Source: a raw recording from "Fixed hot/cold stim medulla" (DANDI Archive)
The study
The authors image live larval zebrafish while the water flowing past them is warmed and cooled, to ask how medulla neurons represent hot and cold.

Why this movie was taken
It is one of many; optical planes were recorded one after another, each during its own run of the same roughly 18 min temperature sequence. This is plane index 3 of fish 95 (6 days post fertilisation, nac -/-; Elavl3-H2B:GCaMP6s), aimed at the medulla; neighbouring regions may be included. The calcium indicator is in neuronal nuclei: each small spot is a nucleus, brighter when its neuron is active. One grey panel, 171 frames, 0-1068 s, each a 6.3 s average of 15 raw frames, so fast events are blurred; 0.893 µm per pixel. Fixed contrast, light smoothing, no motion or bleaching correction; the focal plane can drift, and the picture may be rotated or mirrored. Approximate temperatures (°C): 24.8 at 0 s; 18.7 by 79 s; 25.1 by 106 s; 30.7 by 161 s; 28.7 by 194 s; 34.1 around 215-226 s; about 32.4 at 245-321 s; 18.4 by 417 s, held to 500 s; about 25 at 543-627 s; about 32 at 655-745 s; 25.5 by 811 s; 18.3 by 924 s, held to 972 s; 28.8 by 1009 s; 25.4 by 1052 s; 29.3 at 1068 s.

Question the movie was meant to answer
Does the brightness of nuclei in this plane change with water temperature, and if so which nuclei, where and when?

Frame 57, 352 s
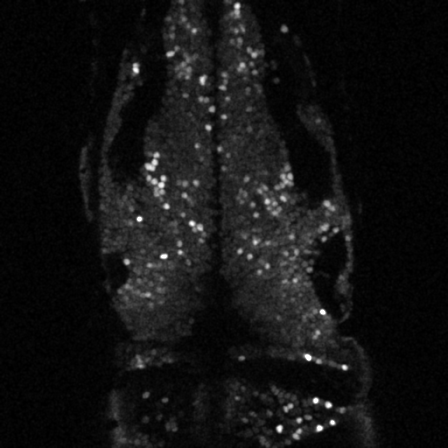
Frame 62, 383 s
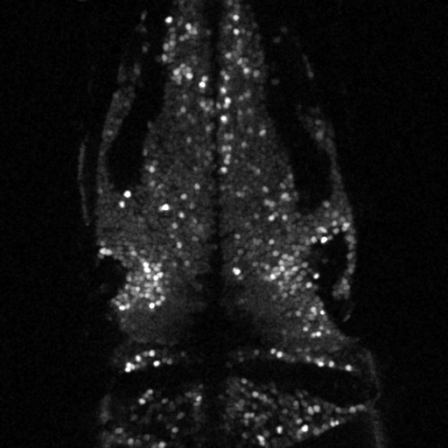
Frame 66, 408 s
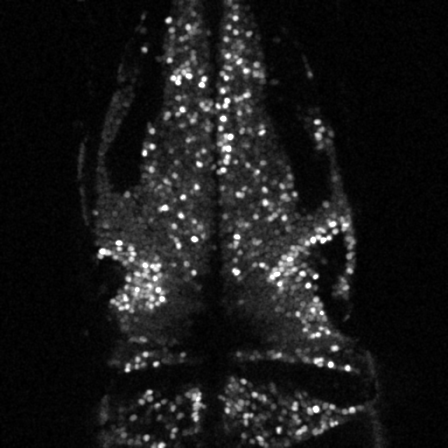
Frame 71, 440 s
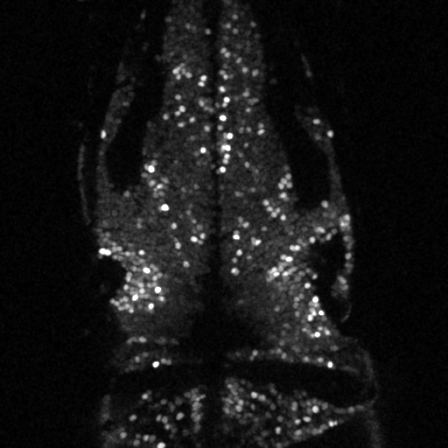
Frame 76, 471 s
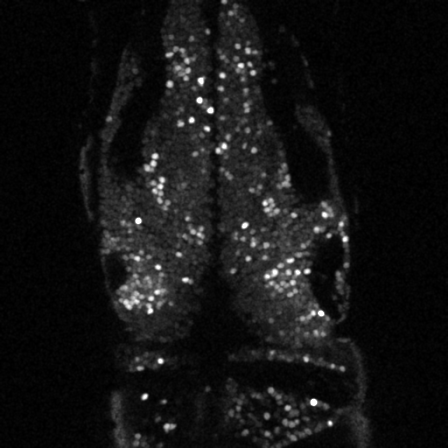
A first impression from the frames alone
One compact inner-edge group appears active at both temperature extremes and weaker near 25 °C. The notes assign hot-hold activity here to the warm population and cold-hold activity to the inner-edge cooling/cold groups. The bright patch, however, sits in almost the same place relative to the midline and cavity at 270-333 s and 748-760 s (30-32 °C) and at 471-515 s and 911-974 s (cold). At 119 s and 635 s it is weaker. At 333 s and 484-515 s the small oval arrangement of nuclei also looks alike. If these are the same cells, they respond to both hot and cold (a U-shaped or salience/arousal code), not to one modality. The corresponding group on the other side is clearly strong in the cold and weak in the heat, so the code may be lateralised or the two sides may be cut at different depths. Seen: the co-located bright groups. Inference: that they are the same neurons, with U-shaped tuning.

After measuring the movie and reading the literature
Fish hindbrain cell group brightens at both extremes
In one young zebrafish, 8 of 13 nuclear spots in two matching hindbrain clusters glowed more in both cold and hot water than in mild water after focus drift was allowed for, but the recording cannot show that the very same cells did both.

What could not be shown comes first. To claim neurons tuned to both heat and cold, one must follow single nuclei at fixed depth. This movie allows only a narrow depth overlap, no adjacent plane was available, and the substitute tests leaned the other way: fitted to brightness increases alone, hot and cold centres differ by 0.9-2.2 px for B-F and 0.9-3.0 px on the left, and a hot cell and a cold cell about one nuclear depth apart fit C to F, and four left spots, better than one cell.

The observation itself holds. A small oval of nuclei beside the elongated caudal hindbrain cavity looks alike in hot and cold water. Because focus moves with temperature, I recovered a depth coordinate for every frame and compared matching depths. At the shared depth, 4 of 7 right spots and 4 of 6 left spots, 8 of 13 in one fish, exceed every neutral frame at both extremes. Neutral there is only four frames, all warming after cold. Holds extend the result on the right: 32 C beats 25 C at the deeper level (F 55 vs 14), and 18 C beats 24 C at the shallower level (E 82 vs 12), though C rises little or not at all in cold there. It is not general brightening: A is cold-only, G largely hot-only, and control nuclei respond to one extreme.

The apparent one-sidedness is partly the cut; the left group is out of focus in most hot frames, but its heat response is also weaker and in simple discs clear only in c and f.

Could processing have produced this? Averaging over 6.3 s cannot merge hot and cold periods that are minutes apart. Optical sectioning can: each spot may blend two nuclei stacked in depth, and this is the live rival. Display clipping limits amplitudes of the brightest spots, and smoothing lets close neighbours mix.

Same-cell tuning favours raw spot centres that agree within about 1 px, but resting fluorescence would give that too. I put it at 48%, separate cells at 43%. Thermal drive, arousal and movement are untested as causes; no behaviour is in the record. A field-wide test failed its neutral control and is discarded. The other movies viewed cut different levels.

No source paper was found. The nearest opened paper reports neurons tuned to both cooling and warming in mouse insula; flies and mouse spinal cord have related cells. A sustained fish hindbrain example would be a new case of a known kind, awaiting volume imaging.

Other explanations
(1) Different hot and cold nuclei interleaved or stacked, about 43%. For: two-cell model preferred by BIC 17, 68, 40, 42 for C, D, E, F and 24, 24, 56, 37 for left b, c, e, f (a only 4; h not read, output cut); increase maps correlate 0.50 right and 0.37 left, with displaced maps (3 px or more) reaching 0.46 and 0.43. Against: depth and temperature history are confounded in that fit; B shows no preference; raw centres coincide. (2) Depth drift alone, about 4%: depth-matched neutral frames are dimmer. (3) Global brightness, sensor temperature dependence or display scaling, under 3%: neighbours are hot-only, cold-only or neutral-preferring. (4) Slow decay or a cooling response in the 30 C frames: probably contributes, since 28-30 C during warming evokes little; does not explain the 32 C hold vs 25 C hold. (5) Arousal or movement: compatible cause, no behaviour recorded; the group also joins the widespread burst at frame 142.

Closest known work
Nearest opened: PMC9946826 (opened in part), mouse posterior insular cortex: neurons broadly tuned to cooling and warming. Same tuning type; different species and brain level. Left as new, if cell identity holds: a sustained example in larval zebrafish hindbrain. PMC10624821 (opened in part): fly TPN-III neurons driven by hot and cold receptors, but transient and largely independent of absolute temperature. PMC8374708 (opened in part): mouse lamina I projection neurons; 18 of 72 mechanosensitive cells responded to heating and cooling as well. PMC12151342 (opened in part): larval zebrafish neurons mixing temperature and behaviour, not hot plus cold. PMC10310322 (abstract only).

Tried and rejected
Field-wide coincidence of heat- and cold-rising spots (12-27 vs 1-2 by random shift in the main movie): rejected, since neutral-minus-neutral peaks coincide as strongly (24 of 39). Strict version in other movies (15 of 37 in fish 91, 1 of 40 in fish 94) rejected for the same reason. Rostral round-cavity group as the target: mainly cold-active at matched depth. Simple lateralised code: not needed, since four left spots also pass, though the left heat response is weaker. One- versus two-cell depth fits: favour two cells but confounded.

